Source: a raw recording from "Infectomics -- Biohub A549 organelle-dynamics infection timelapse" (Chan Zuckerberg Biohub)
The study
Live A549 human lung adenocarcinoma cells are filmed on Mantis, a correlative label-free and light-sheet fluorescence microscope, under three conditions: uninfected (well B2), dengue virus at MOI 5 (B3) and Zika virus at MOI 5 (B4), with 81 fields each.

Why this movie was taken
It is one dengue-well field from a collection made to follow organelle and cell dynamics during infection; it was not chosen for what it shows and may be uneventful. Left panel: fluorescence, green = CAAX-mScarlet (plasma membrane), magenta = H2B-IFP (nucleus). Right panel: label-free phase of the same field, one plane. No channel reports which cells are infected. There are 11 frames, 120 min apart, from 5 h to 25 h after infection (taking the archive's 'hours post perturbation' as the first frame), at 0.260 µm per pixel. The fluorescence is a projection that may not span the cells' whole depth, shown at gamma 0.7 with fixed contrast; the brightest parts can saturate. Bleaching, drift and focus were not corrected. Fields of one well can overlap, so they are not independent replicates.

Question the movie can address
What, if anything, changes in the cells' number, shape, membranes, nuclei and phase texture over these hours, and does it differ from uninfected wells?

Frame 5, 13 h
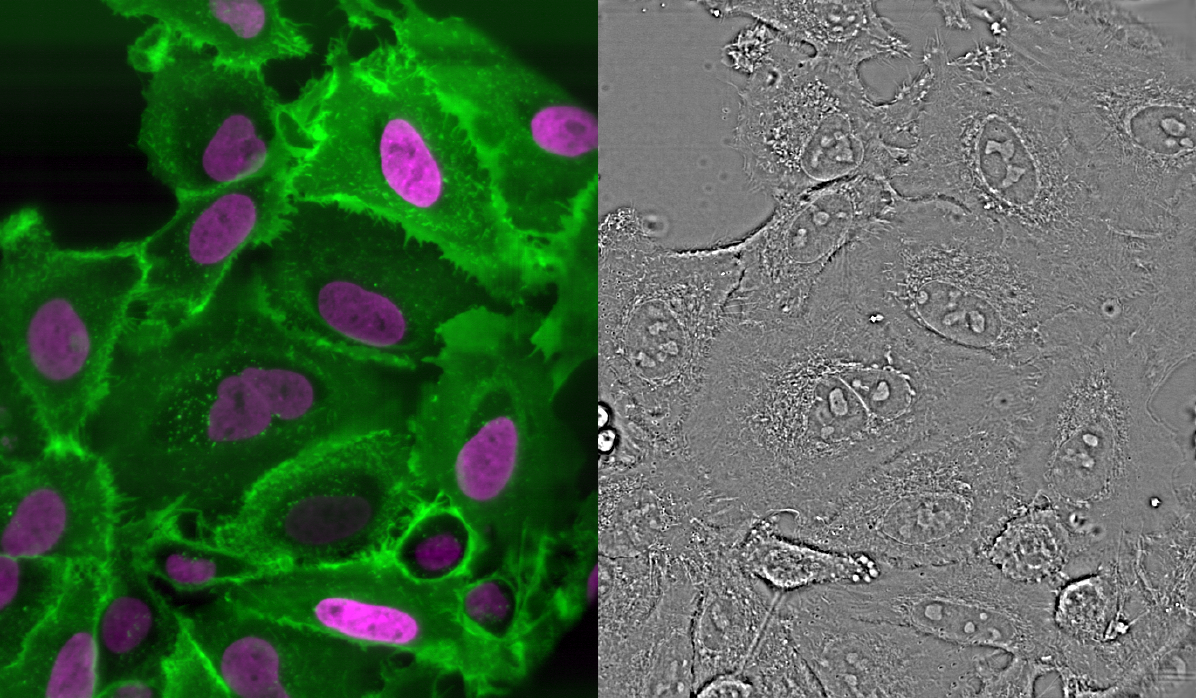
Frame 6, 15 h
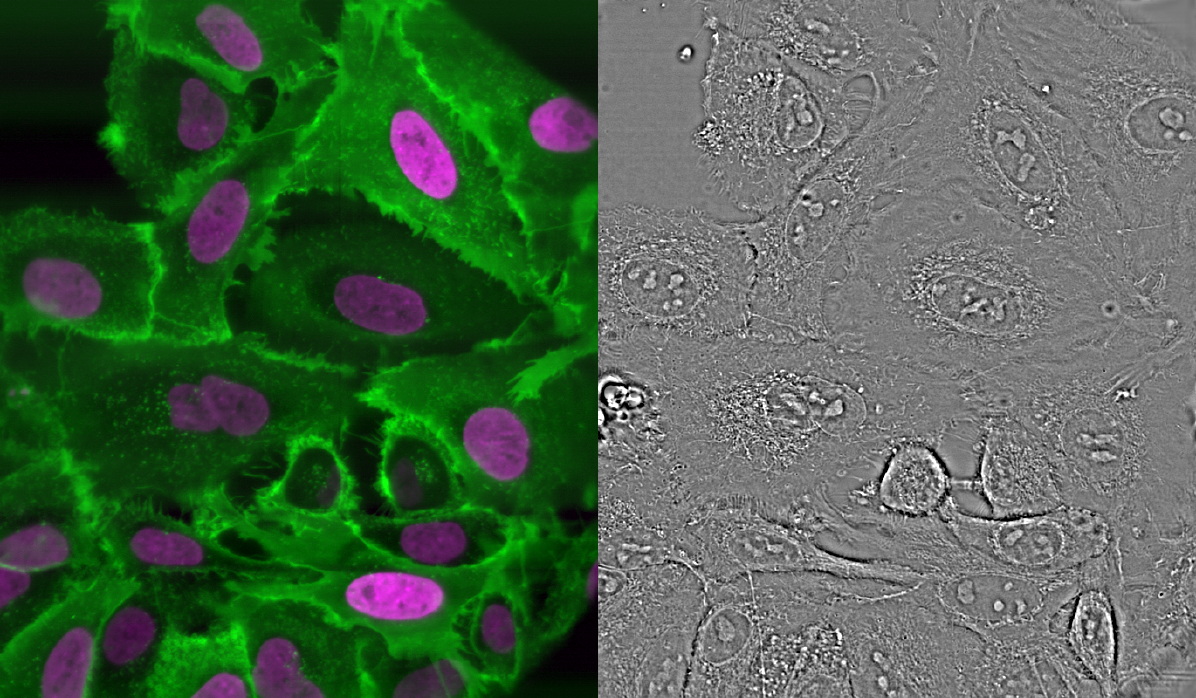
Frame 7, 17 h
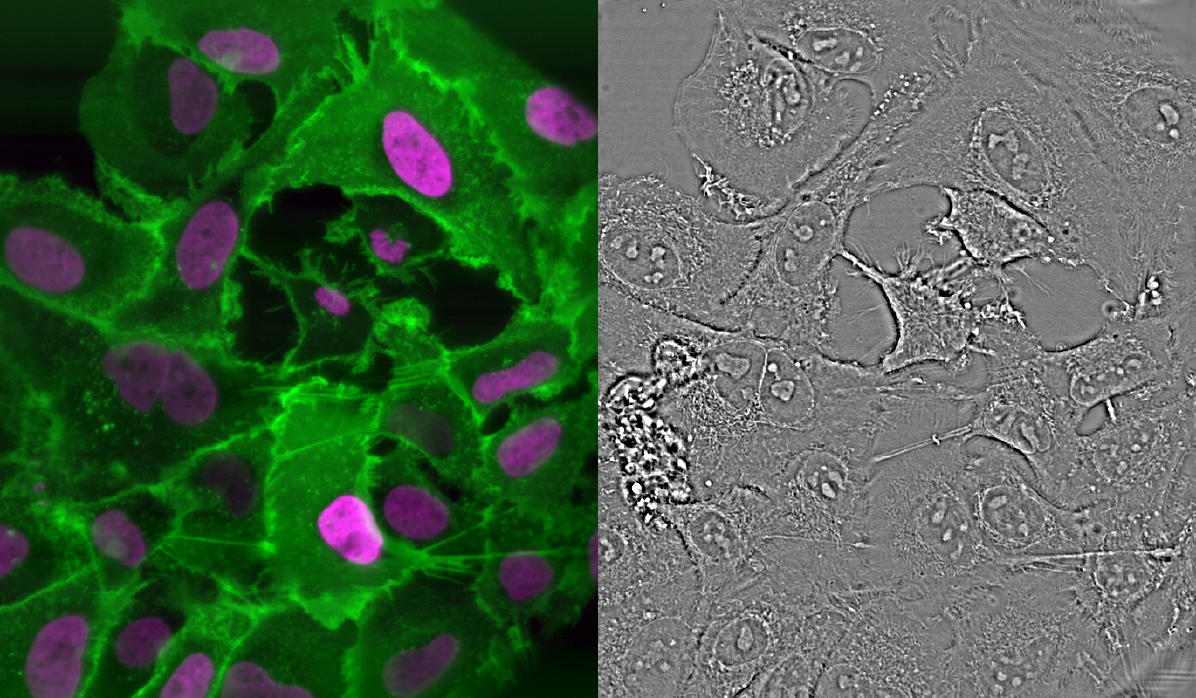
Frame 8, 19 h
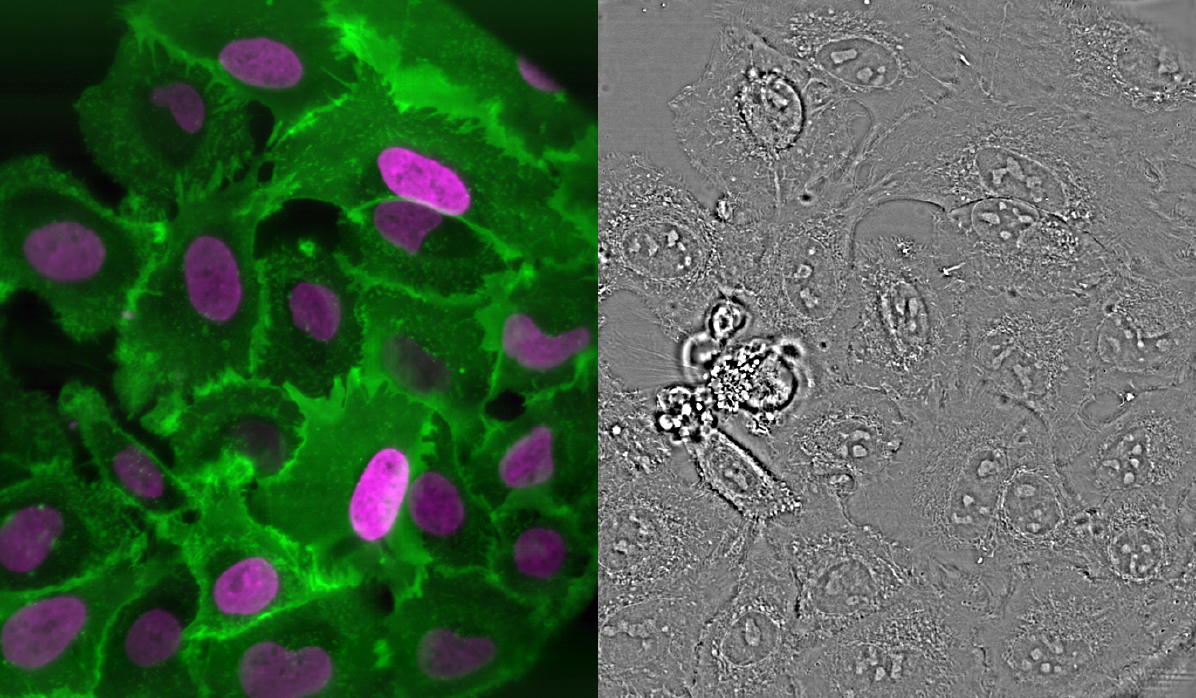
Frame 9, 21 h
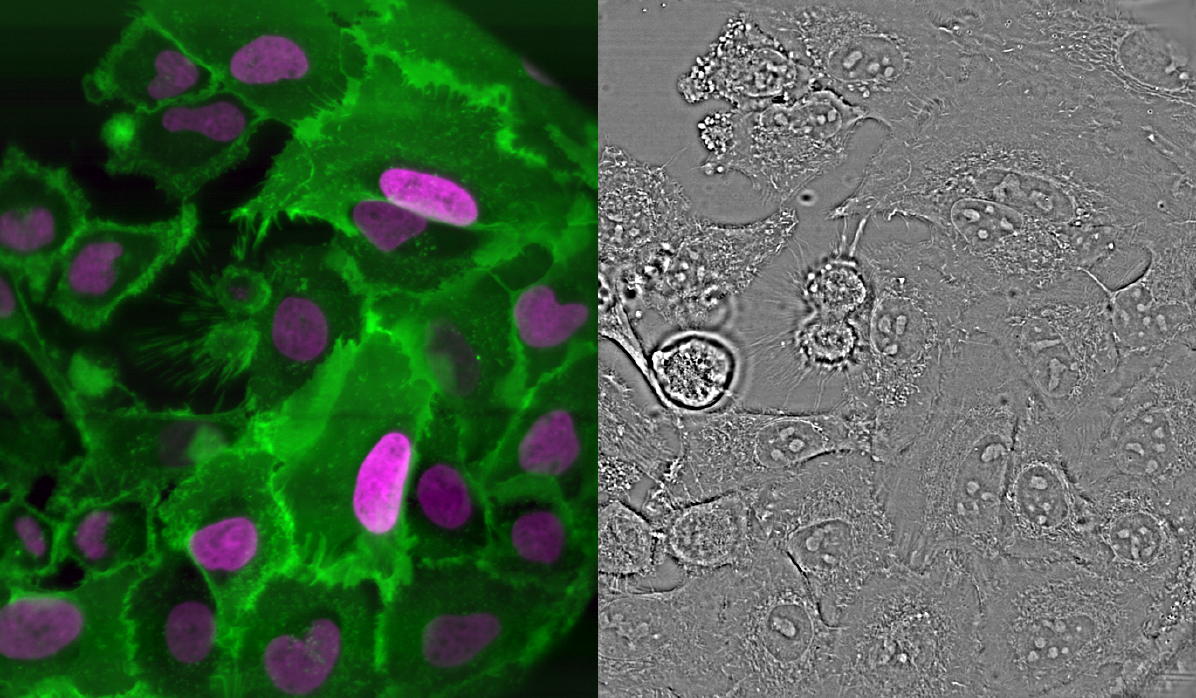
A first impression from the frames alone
Vacuolation follows lineage: every clearly affected cell is a probable daughter of a division seen in the film. Seen: both oval-nucleus daughters vacuolate by 23 h and both early spindle-cell daughters by 25 h; one left-hand daughter and one faint-H2B daughter also do. No cell that stayed undivided is clearly affected. Inference: an infection or stress state passed from the mother through cytokinesis could make sisters alike. Alternatively, small recent daughters may swell more readily or simply be thicker and easier to score. The number of families is small, and several divisions are inferred without a mitotic figure.

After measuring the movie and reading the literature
Late vacuoles: no division needed, sisters perhaps alike
In this dengue-well field all six cells that fill with bubbles late in the film trace to earlier divisions, but at least one never-divided cell in another field of the same well does the same, and whether sister cells share the trait is hinted at but not settled by the few families available.

The needed tests first. Blind scoring over all fields and age matching were not done, and infection status cannot be read. Three tests were run: undivided cells in other fields (against the rule), sister concordance with fixed counts (no excess), and distance-matched sisters against non-sisters (in favour of sister likeness).

By 23-25 h some cells fill with dark, honeycomb-like vacuoles. In the main field 6 of 6 such cells trace to a division, one by inference, and 0 of 8 scored undivided cells are affected. As 16 of 24 scored cells are daughters, the enrichment is borderline (p 0.03-0.06), even counting sisters as independent.

As a rule it fails. In B_3_001000 one large flat cell keeps a single nucleus through 11 of 11 frames, its area never halving, and is among the most heavily vacuolated at 23 h. A neighbour and a cell in B_3_000005 are probably undivided too, but a frame-edge cut and an ambiguous link leave doubt. Vacuoles appear at similar film times after delays of about 4 to 16 h from division, so the trigger follows the clock more than the division.

Are sisters alike? Of eight main-field families two have both daughters affected, two have one and four have none. With six affected cells dealt at random, two or more full pairs arise 22% of the time. Yet sisters within 36 um agree in 6 of 7 pairs and equally near non-sister daughters in 2 of 10 (shuffle p = 0.007; 0.042 within 52 um). B_3_001000 adds a probable doubly affected pair; with the main field, p is 0.04-0.08. These tests are post hoc, small and not blind, and they disagree. I first read the fixed-count result as refuting sister likeness; the distance-matched result makes that too strong. A weak likeness stays open.

Seen: vacuoles, divisions, and clearing in three cells within one 2 h frame. Untested: dengue as cause, inheritance through cytokinesis. No mother is visibly vacuolated before dividing. One uninfected cell has a small droplet cluster and the Zika field has no honeycomb cells, but that is one field each.

Imaging limits: fluorescence projection cannot create phase vacuoles, but the single phase plane may hide them or mimic clearing, and 2 h sampling with a cropped field can hide divisions or mislink sisters.

The nearest opened paper, PMC6039982, already shows A549 sisters sharing inherited vacuoles under a toxin; flavivirus vacuolization is known for Zika. What might be new, likeness without a vacuolated mother in a dengue well, needs blind scoring of many families.

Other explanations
1. State shared by sisters (infection, stress or cell-intrinsic), 40% that some likeness is real; that it is infection passed through cytokinesis, about 10%. For: A/B, C/D and the probable B_3_001000 pair; distance-matched test. Against: E and F discordant; p = 0.22 on fixed counts; an unaffected oval-cell-like majority of families.
2. Recent daughters are smaller or thicker and vacuolate or score more easily, about 25% as a contributor. For: 6/16 against 0/8 in the main field; C and D compact. Against: the large flat undivided cell in B_3_001000; 10 of 16 daughters not affected.
3. Chance with many daughters (16 of 24 scored cells), about 50% for the main-field enrichment. For: Fisher p 0.059 with non-independent cells; rule fails elsewhere. Against: the p falls to 0.029-0.04 under stricter lineage calls.
4. Local cues, such as dead-cell debris, about 20% as a contributor. For: F and both left cells of B_3_001000 touch refractile debris. Against: no obvious contact for A-E, judged by eye; near non-sisters often disagree (8 of 10).
5. General culture or light stress, about 20% as a contributor. For: the droplet cluster in one uninfected cell; late rise of whole-field dark texture in control and Zika too. Against: no honeycomb cells in those two fields.
6. Focus: a single phase plane may hide vacuoles in a sister or mimic clearing. Not testable here.

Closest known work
PMC6039982 (opened at passages): nearest. A549 under yessotoxin; sisters share vacuoles inherited from the mother (Figs 11-12) and tend to die alike. Same cell line and lineage question; differs in that a toxin is used and the mother is already vacuolated. What would be left as new is only sister likeness for late vacuoles in a dengue-exposed culture with a clear mother, and that is not established here.
PMC6299096 (opened at passages): sister fates correlate under cisplatin and distance-matched unrelated cells do not; the proper control design.
PMC7508361 (opened at passages): Zika in myoblasts, paraptosis-like vacuolization; cites Monel et al. 2017 (not opened). No lineage.
PMC8121593 (abstract only): dengue and vacuolization of monocytic phagocytes. No lineage.
PMC9555206 (abstract only): Zika-induced vacuoles in neural progenitors. No lineage.

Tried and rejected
Ring texture as a classifier: debris and neighbours score as high as vacuoles. Whole-field dark-pixel fraction: rises in all (main 2.8 to 5.3%, uninfected 2.8 to 4.1%, Zika 2.7 to 5.1%), so not dengue-specific. Automatic segmentation missed faint nuclei and split or merged others. A granular sister pair in B_3_003005 (bright granules, not dark vacuoles) was not counted; both sisters look alike, and counting it lowers the concordance p from 0.22 to 0.12. Pooling 17 estimated families from all four dengue fields gives p = 0.014, but the family count in the other fields was only roughly estimated and fields differ in rate, so I do not rely on it. Not run: blind scoring, age matching, the remaining dengue and two control movies; not possible: infection status.

